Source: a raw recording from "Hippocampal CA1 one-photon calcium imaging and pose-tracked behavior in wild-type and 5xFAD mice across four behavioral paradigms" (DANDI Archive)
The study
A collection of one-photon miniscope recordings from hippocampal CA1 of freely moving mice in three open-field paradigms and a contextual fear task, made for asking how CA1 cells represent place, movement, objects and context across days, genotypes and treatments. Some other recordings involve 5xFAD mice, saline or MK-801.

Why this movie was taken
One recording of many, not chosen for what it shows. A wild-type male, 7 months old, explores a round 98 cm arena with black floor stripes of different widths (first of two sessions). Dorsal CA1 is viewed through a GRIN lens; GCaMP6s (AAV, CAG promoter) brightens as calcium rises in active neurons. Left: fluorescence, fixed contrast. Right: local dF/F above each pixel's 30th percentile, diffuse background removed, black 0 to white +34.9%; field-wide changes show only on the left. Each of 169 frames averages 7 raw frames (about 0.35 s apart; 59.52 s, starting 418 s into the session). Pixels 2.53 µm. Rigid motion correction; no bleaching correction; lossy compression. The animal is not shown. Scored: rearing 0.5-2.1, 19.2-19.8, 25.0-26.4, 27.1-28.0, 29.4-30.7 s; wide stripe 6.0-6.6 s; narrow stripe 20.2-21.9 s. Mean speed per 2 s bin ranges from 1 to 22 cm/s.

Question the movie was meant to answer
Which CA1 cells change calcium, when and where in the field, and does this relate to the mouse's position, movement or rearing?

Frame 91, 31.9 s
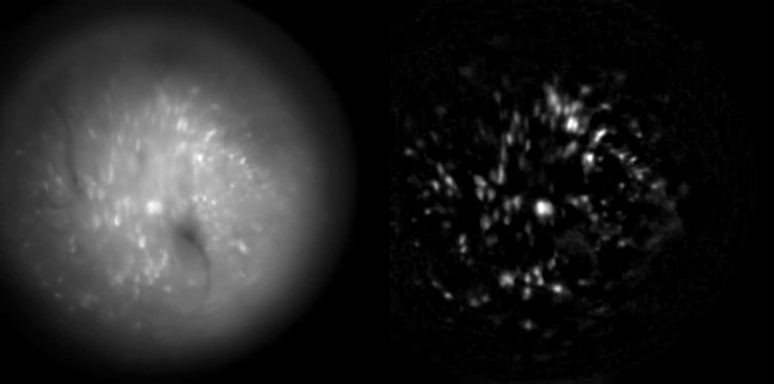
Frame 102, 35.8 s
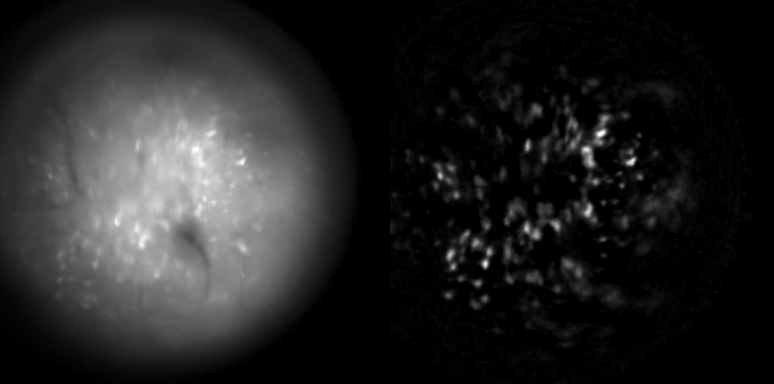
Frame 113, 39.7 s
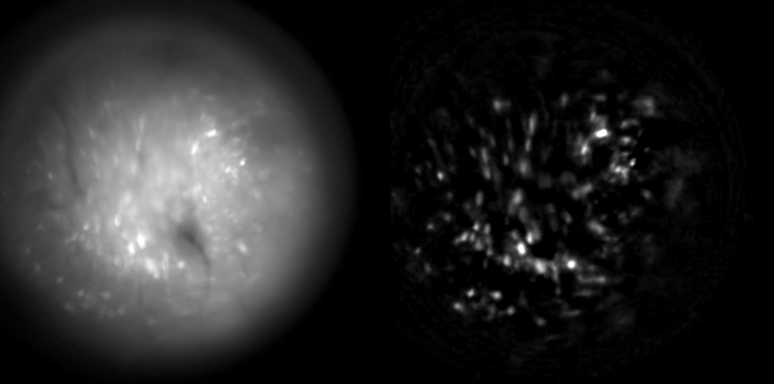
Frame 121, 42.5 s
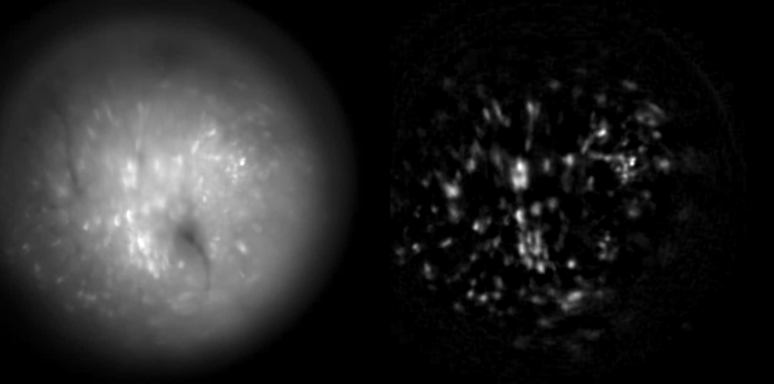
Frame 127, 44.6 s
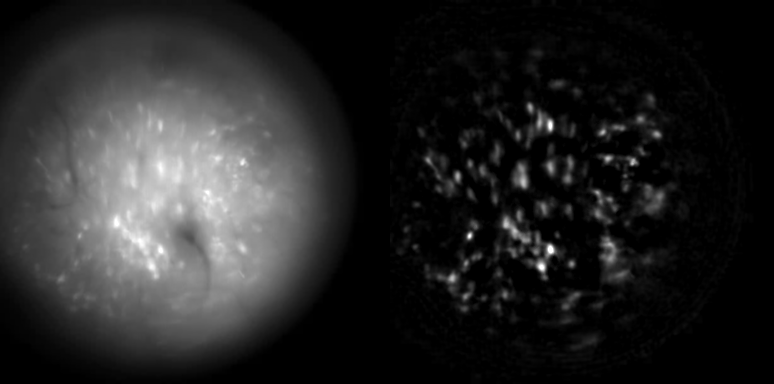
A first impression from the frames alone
Soft relative brightening over the lower vessel during rest: possible change in vessel calibre or blood content. Smooth, structureless haze in the dF/F view lies on the vessel's dark patch at about 31.9-34.0 s and again at about 49-54 s. I matched the two panels by eye. The mouse was almost still by the wall both times, and the haze is not evident at 36-47 s. A vessel holding less blood absorbs less light, so its pixels would brighten without any neuron firing. In general, hippocampal and cortical vessels can change calibre with movement and arousal, so constriction after stopping is a plausible guess. Two less interesting causes are possible: background subtraction may overcorrect a dark patch when the whole field dims, or a deep cell may glow through. The earlier notes mention haze only beside this vessel. If blood is the cause, part of the link between field brightness and speed could be vascular.

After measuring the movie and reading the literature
Vessel glow comes from background subtraction
A soft glow over a dark blood vessel in the processed movie appears when the whole picture dims, because the processing subtracts too large a dimming from an already dark patch; the vessel itself gets darker, not brighter, in the raw picture.

First, what could not be done: uncompressed frames and a calcium-insensitive channel were unavailable, and vessel narrowing below about 10% would be missed. The explanation is clean in 2 of 2 sessions of one mouse, not in every mouse tested.

The lower dark patch in this CA1 field looks like a vessel shading the fluorescence. The haze on it is real in the display in both named periods, about +3.2% against +0.7% at 36-47 s. It does not show a vessel holding less blood. In the unprocessed panel the same pixels darken, by 9.2% and 8.6%, with the surrounding tissue. Less blood should have raised the vessel's brightness relative to its surround; the raw ratio instead stayed flat or fell slightly, 0.751 and 0.757 against 0.762. Core width did not follow the haze. The tail was shallower in the first period, but equally so at 18-28 s without haze.

The display's arithmetic explains the haze. It subtracts the local median change, in counts, from bright and dark pixels alike. A patch at three quarters of its neighbours' brightness loses fewer counts as the field dims, so subtracting the neighbours' loss makes it seem to brighten. A motionless, cell-free picture dimmed by measured field brightness makes the same haze. Scaling the subtraction to local brightness removes the excess, and the darkest pixels gain the predicted amount. The fit is imperfect: the simplest version overpredicts 12-18 s, and some neighbouring pixels gain about 1-2% more than predicted.

Rest is not the driver. Once background is held fixed, haze has no clear link with speed in 4 of 4 patches. Dim frames have as much haze when the mouse moves (19.1, n = 6) as when slow (19.0, n = 36). In the later session haze was 14.1 at 37-47 s while the mouse ran at 16.5 cm/s.

Other mice are less clear. H19 repeats only in part, and its raw ratio rises with the haze, so real local light contributes there. H13's edge streak is too dim for a valid test. H04 and H09 lack a dark patch.

Whether blood contributes to the field's speed-linked brightness is untested; this haze is no evidence for it. Real blood occlusion has been measured with GFP in cortex (PMC12119086). Background residues in one-photon imaging are known (PMC5871355), leaving nothing biologically new. The record reports no such haze and no source paper was found. I judge this a display artefact, about 93%.

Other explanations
Constriction or less blood at rest as the cause of the haze: about 2%. Raw ratio does not rise in either period. Core width 24.7 and 23.9 px against 23.8 px at 36-47 s. Against my reading: tail depth was shallower in window 1 (0.183 against 0.223 at 36-47 s), the sign constriction would give; but it was 0.180 at 18-28 s without haze and 0.220 in window 2, and r(tail depth, haze) = 0.14. Controls: injected 2% and 4% core brightening gave residuals 1.51 and 2.64 against 0.38 observed (outside sd 0.57); a 10% narrowing moved width 24.15 to 22.68 px (outside sd 0.76). A 1% brightening (0.95) or 5% narrowing would be marginal. 
More absorption at rest: not excluded; opposite sign to the reader's guess. Ratio vs speed r = 0.41, p = 0.12 here; -0.12, 0.07 and 0.45 elsewhere, none below p = 0.05. Offset or out-of-focus light could give the ratio's link with background (r = 0.77). 
Deep cell or out-of-focus glow as the main cause: about 3%. The core dims in raw frames and the cell-free model makes the haze. It may add a little. In H19 the raw ratio rises with the haze (r = 0.75), so there a real local signal contributes. 
Motion or focus: about 2%; shifts are at most 1.1 px and |r| between any width or depth measure and haze is at most 0.22.

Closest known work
Nearest: PMC5871355 (CNMF-E; opened in passages): one-photon background mixes out-of-focus light, vessel haemodynamics and field-wide changes; errors in it corrupt signals; a vessel is simulated as a background source. Same: an inadequate background model leaves residue. Differs: a median-subtraction error on a static dark vessel was not in the passages read. Nothing biological is left as new. 
PMC9205633 (Minian; passages): residues from background-removal window size; no vessel case in passages read. 
PMC12119086 (passages): GFP shows real haemodynamic occlusion in cortex, predicted to vary inversely with vessel cross-section; here the effect is arithmetic. 
PMC8160329 (passages): CA1 vessels dilate less than V1 vessels to local activity, by two-photon vessel imaging. 
PMC6327063 (abstract only): a miniscope with a blood-volume channel.

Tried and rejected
First flank ring (V/F): contaminated by cells firing in the ring (steps near 15 and 44 s), replaced by the local median; its sign agreed (0.675, 0.676 against 0.692). Left vessel: haze 3.2 in window 1 and 10.2 in window 2, with shading of only about 10%; nearby cells dominate, so it is not a useful test. Pixelwise spatial match was only modest (r = 0.29, 0.47) because quiet pixels still carry activity. H13 streak: additive re-run predicted 14% where 1.7% is shown, because dim pixels are damped and the signal is near the floor; scaled re-run gave 1.46% dim and 9.30% bright, so it is rejected as a replicate. The fitted background residual would absorb a vascular signal locked to the background, so the ratio test carries that point. Circular-shift p values rest on few independent epochs. 
Could the movie-making produce this? Yes: that is the conclusion for the local subtraction. Seven-frame averaging hides faster vessel changes, the 59.5 s excerpt has only two main haze periods, and 8-bit lossy frames were all I could measure.

